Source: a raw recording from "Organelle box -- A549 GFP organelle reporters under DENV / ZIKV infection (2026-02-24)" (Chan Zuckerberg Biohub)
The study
Live A549 human lung adenocarcinoma cells, each well carrying one GFP-tagged organelle marker, were imaged in 3D every 6 hours on a spinning-disk confocal, in two uninfected wells, one Dengue-virus well and one Zika-virus well.

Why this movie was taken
It is one of 9 Zika fields with the MAP4 marker (well D1), alongside 8 Dengue fields (C1) and 18 uninfected fields (A1, B1), collected to compare an organelle across conditions. It was not chosen for its content and may be uneventful. Left: GFP-MAP4, a microtubule marker, as a maximum projection that may not span the cells' whole depth (gamma 0.7, fixed contrast, brightest parts can saturate). Right: label-free phase of the same field, one plane, reconstructed from brightfield. 0.352 µm per pixel. Only 4 frames, at 0, 6, 12 and 18 h after the first; filming began a few hours after virus was added, exact delay and dose not given. No channel reports which cells are infected. Cells can move, divide or detach unseen between frames. Bleaching, drift and focus are uncorrected. Fields of one well may overlap and are not independent replicates.

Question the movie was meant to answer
Do the microtubule marker's distribution, cell shape or cell number change over 18 h in a Zika-exposed well, and does any change differ from uninfected wells?

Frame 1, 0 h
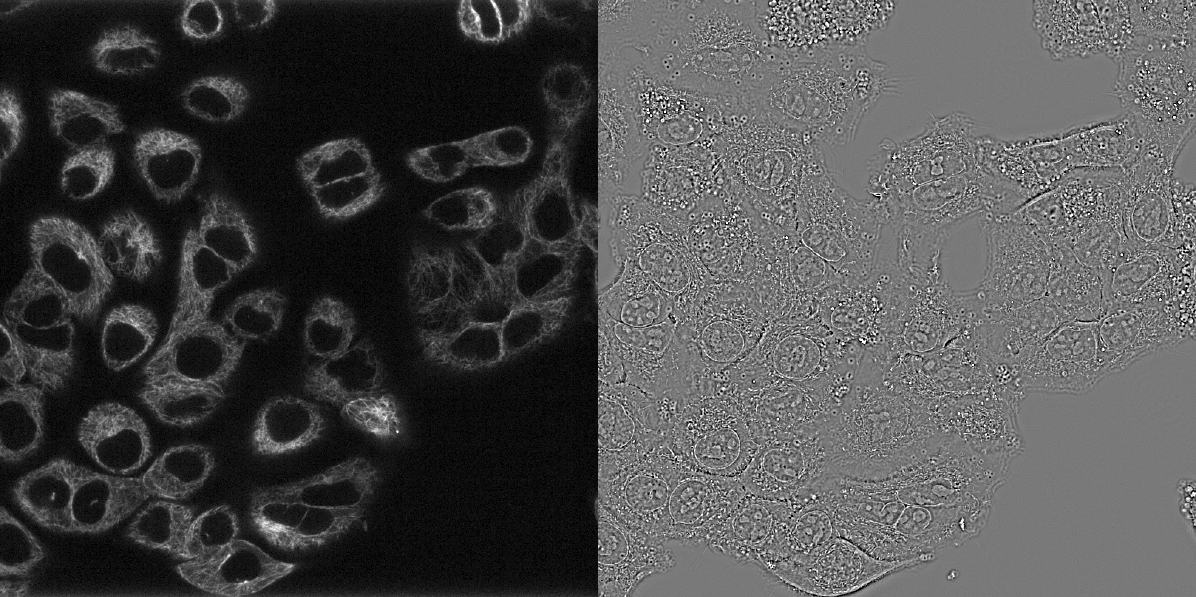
These A549 cells are an epithelial line that grows as spreading islands; here thin, flat cytoplasm already links two crowded areas, leaving one enclosed gap between them and bare substrate around, about 23% of the field in all. In each cell, microtubules support shape and serve as tracks on which motors position the ER, Golgi and endosomes. GFP-MAP4 binds along the microtubule lattice, so it reports the polymer network rather than any virus. Zika replicates on remodelled ER membranes; in A549 cells fixed about a day after infection, its replication vesicles cluster on one side of the nucleus at the microtubule-organizing centre, with a microtubule cage around vesicles and nucleus (PMC13288479). The movie asks whether anything similar, or a loss of cell shape or number, develops here over 18 h.

At this first time point, the cells hold mostly intact interphase arrays: fine filaments wrap each MAP4-free nucleus and often thicken on one side of it, probably where the centrosome and Golgi sit. That asymmetry is ordinary in uninfected fields too, so it cannot by itself be read as a viral cage. Several closely paired nuclei with a MAP4 seam between them may be recent sisters, but no clear spindle is visible. One cell at an island margin has an unusually dense, bright microtubule mass, yet phase shows flat granular cytoplasm there, so it is not rounding for mitosis. Phase shows flat cytoplasm reaching well beyond the MAP4 signal, probably because the projection misses the thin periphery, with droplet-like granules abundant in some cells. Infection status is unknown for every cell.

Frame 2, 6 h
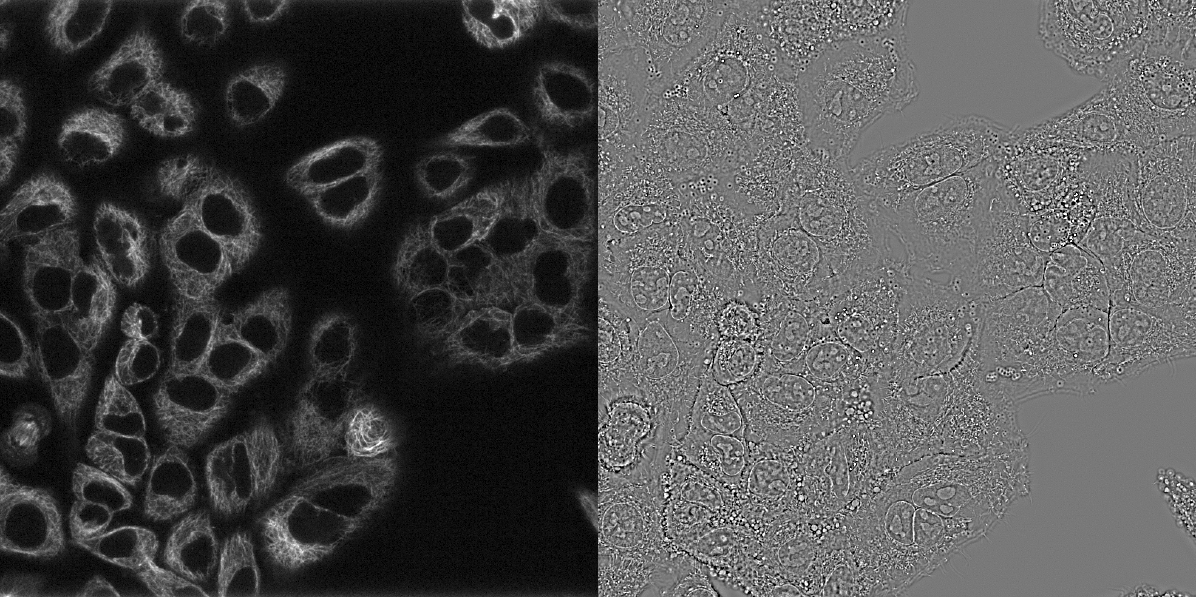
The cells are still dividing and spreading, with no field-wide microtubule collapse. Within the left-hand island, two small rounded cells now meet at a bright MAP4 focus. They are probably daughters in late cytokinesis, joined by the microtubule bundle of the midbody while interphase arrays re-form around their nuclei. A rounded cell near that island's outer side has a dense central MAP4 bundle in a diffuse haze, and phase shows a waist between two lobes, so it is probably in anaphase or starting to cleave. A further hazy cell with a bright focus, cut by the frame edge nearby, may also be in mitosis, so several cells appear to be cycling. The enclosed gap between the two islands has closed in phase, as neighbouring cells spread or moved across it, and bare substrate has fallen from about 23% to 17% of the field.

Most other cells keep filamentous arrays around the nucleus, often denser on one side, as before. The compact bright cell at the margin, or one in its place, remains: six hours is too long for ordinary mitotic rounding, and phase shows no clear rounded outline there. Its dense, swirling filaments could reflect stress, shape or infection; MAP4 alone cannot distinguish these.

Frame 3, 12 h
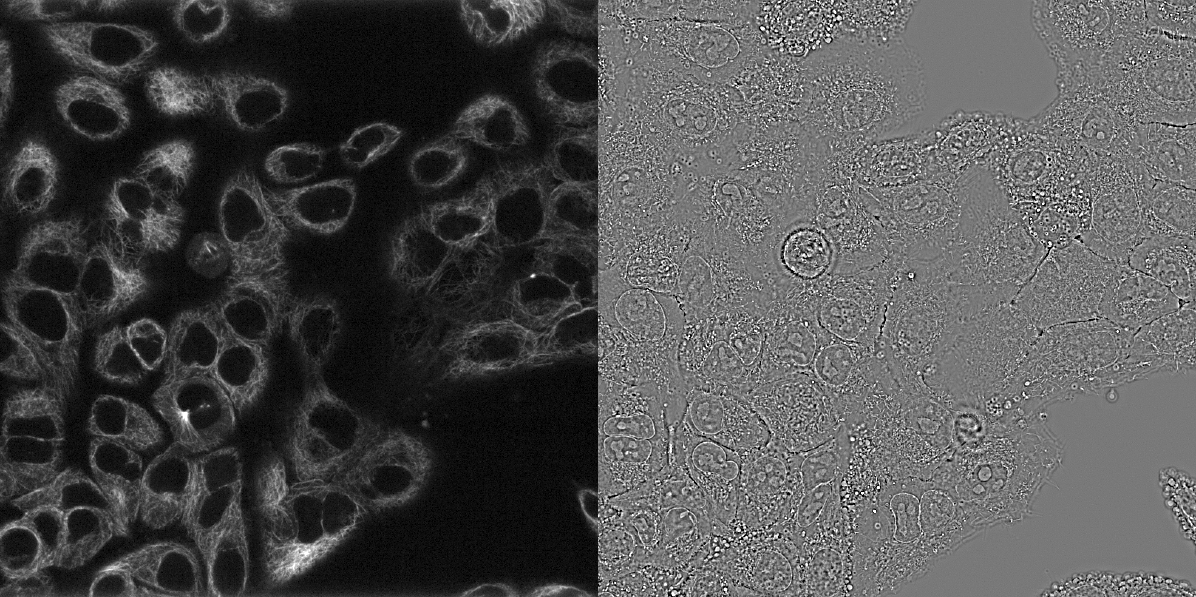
The cells continue to divide and re-spread, with no field-wide loss of microtubules. The likely dividing cell at the left island's edge has been replaced by two adjoining interphase cells whose flattened nuclei face each other across a thin MAP4 seam, consistent with completed division. Where the cytokinesis pair lay, two neighbours now carry continuous perinuclear arrays, though one is still small with a thick MAP4 rim, so re-spreading is incomplete if these are the same daughters. A new rounded cell, sharply ringed in phase, has lost its interphase network and keeps only short, bright MAP4 bundles in a diffuse haze, the pattern of a mitotic spindle. Another cell has a bright focus with radiating filaments beside its nucleus, perhaps a centrosome maturing before mitosis. In the right-hand island a compact MAP4 spot, possibly a midbody remnant, sits beside closely paired nuclei, and two small cells have appeared beside one of the pair that bridged the islands; both suggest further divisions, though migration could also explain the bridge.

The compact bright cell at the margin is gone. Phase shows a small round body, about 11 µm across, near its former place with very little MAP4, so it may have died or detached, but re-spreading is also possible. Elsewhere, one-sided arrays persist as before; nothing here distinguishes a Zika-induced cage from normal asymmetry.

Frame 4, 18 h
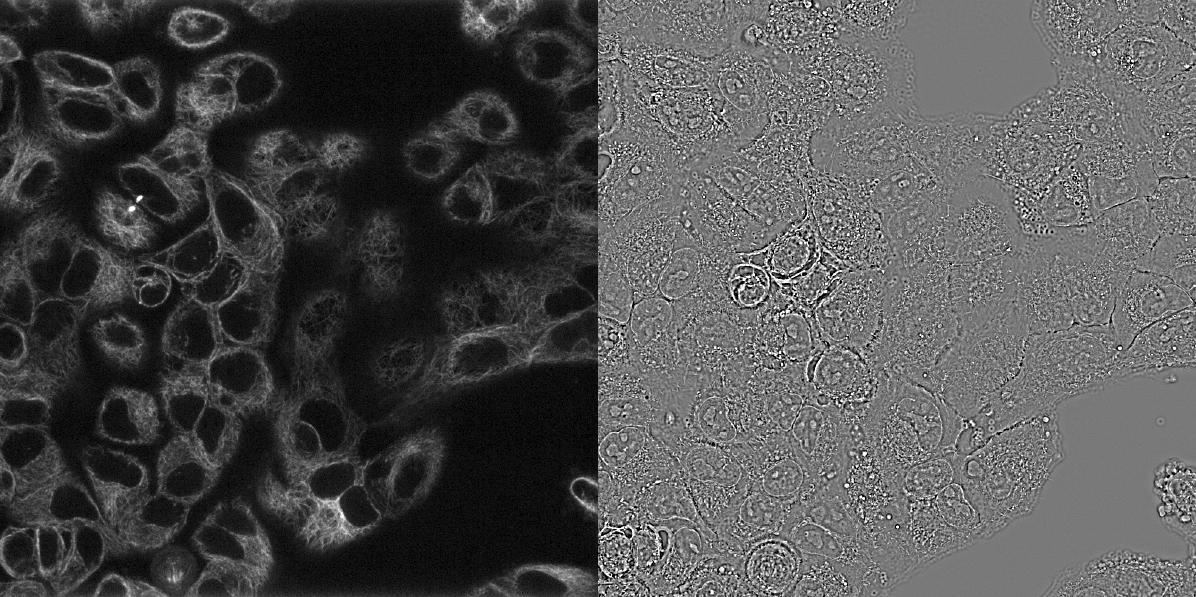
Most cells keep an interphase microtubule network and some still divide, but one cluster in the left island has changed shape. Near the 12 h spindle cell's site, several adjoining cells carry MAP4 mainly as thin rims along their borders with few filaments inside, and phase-sharp gaps have opened between them. In one, the MAP4-free space, about 144 µm² in what is probably the same cell at 12 h, is now about 198 µm² and reaches beyond the nucleus into granular cytoplasm. A small round cell among them, about 13 µm across, keeps a MAP4 rim and inner strand. A second tight group at the island's outer edge shows similar sharp gaps. These cells may be retracting, crowded or re-spreading after division; in infected A549 cultures, rounding begins to lower impedance at about 24 h (PMC9431523), but no marker here ties these cells to virus.

Elsewhere in the left island, two cells are joined by paired bright MAP4 bars with a gap between them, the form of a midbody in late cytokinesis, and both already carry interphase arrays. They lie about 30 µm from the 12 h spindle cell, whose own site now holds two compact cells of the cluster, so those are at least equally likely daughters. A newly rounded cell has a hazy, spindle-like MAP4 pattern, and two cells share a seam close to the earlier centrosomal focus, consistent with division. Spreading has slowed: bare substrate stays near 12–13% of the field.

Fine mesh over nuclei between the islands may reflect a depth shift. The small marginal body is gone, leaving granules and a small gap, favouring detachment. One-sided MAP4 density persists without becoming widespread.

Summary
MAP4-decorated microtubules form a network around each A549 nucleus, supporting cell shape and organelle transport. The cells dismantle this network to build a spindle, then rebuild it after division. From 0 to 18 h most cells kept interphase arrays, often denser on one side of the nucleus, while the islands stayed attached and spread: bare substrate fell from about 23% to 12% of the field, mostly by 12 h.

By 6 h cells had closed the gap between the two islands. A probable anaphase cell and a probable cytokinesis pair showed that some cells were cycling. At 12 h two interphase cells occupied the first dividing cell's site, and another rounded cell held short MAP4 bundles resembling a spindle. At 18 h paired MAP4 bars marked a likely midbody, and another cell was rounding. These links are inferred across 6 h gaps.

One compact, MAP4-bright cell persisted at an island margin at 0 and 6 h. Only a small round body lay near its place at 12 h, and that was gone by 18 h, so the cell probably died or detached. At 18 h a cluster in the left island held MAP4 mainly as thin border rims, with sharp gaps between cells.

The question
This movie answers the question only partly. The microtubule network neither collapses nor becomes caged across the field, and MAP4 brightness within labelled areas stays nearly constant. Shape changes are spreading, mitotic rounding at 6, 12 and 18 h, and the late local cluster of rim-like arrays and gaps. Fully enclosed MAP4-free spaces, a rough stand-in for nuclei, number 29, 36, 36 and 33, so cell number rises early and shows no clear loss; overlapping or edge cells are missed.

Compared with three uninfected fields from two wells, little differs. Those cells also spread (bare substrate 41 to 13%, 36 to 15% and 53 to 28%), divide, and carry one-sided arrays, lobed nuclei and occasional compact bright cells. The late cluster is the best candidate for a difference: long, sharp phase contours doubled between 12 and 18 h here, and a second Zika field shows similar rim-like cells and gaps. A third Zika field showed no such rise, and one uninfected field had as many dark contours at 12 h, so this is not an established Zika effect. Infection is unmarked, fields of a well are not independent, and early changes may precede filming. In A549 cells fixed about 24 h after infection, most Zika-infected cells had microtubule cages (PMC13288479), so the filming window may also end too early.

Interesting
1. Some cells have indented or divided nuclear spaces with MAP4 strands between the lobes, notably one at the field's edge from 0 h onward. This could mean binucleation, failed cytokinesis or nuclear deformation by microtubules. Uninfected fields show similar shapes, so infection is not needed to explain them. A DNA and lamin stain with viral antigen would test it.

2. Several cells between the islands show fine MAP4 mesh across the nuclear region at 18 h. Cells may have flattened while bridging the islands, although a similar mesh in the right island at 0 h, in an uninfected field at 18 h, and possible depth shifts leave my confidence low. Full z-stacks with a membrane marker would measure cell height.

3. In the 18 h cluster, one MAP4-free space extends beyond its nucleus, and a small round cell with a MAP4 rim and inner strand sits beside sharp gaps. Filaments may be displaced by a perinuclear compartment such as a viral factory, or the cells may be re-spreading, retracting or enclosing a neighbour. Confidence in any one is low. Imaging every 5–10 minutes with membrane, caspase and viral reporters would separate them.

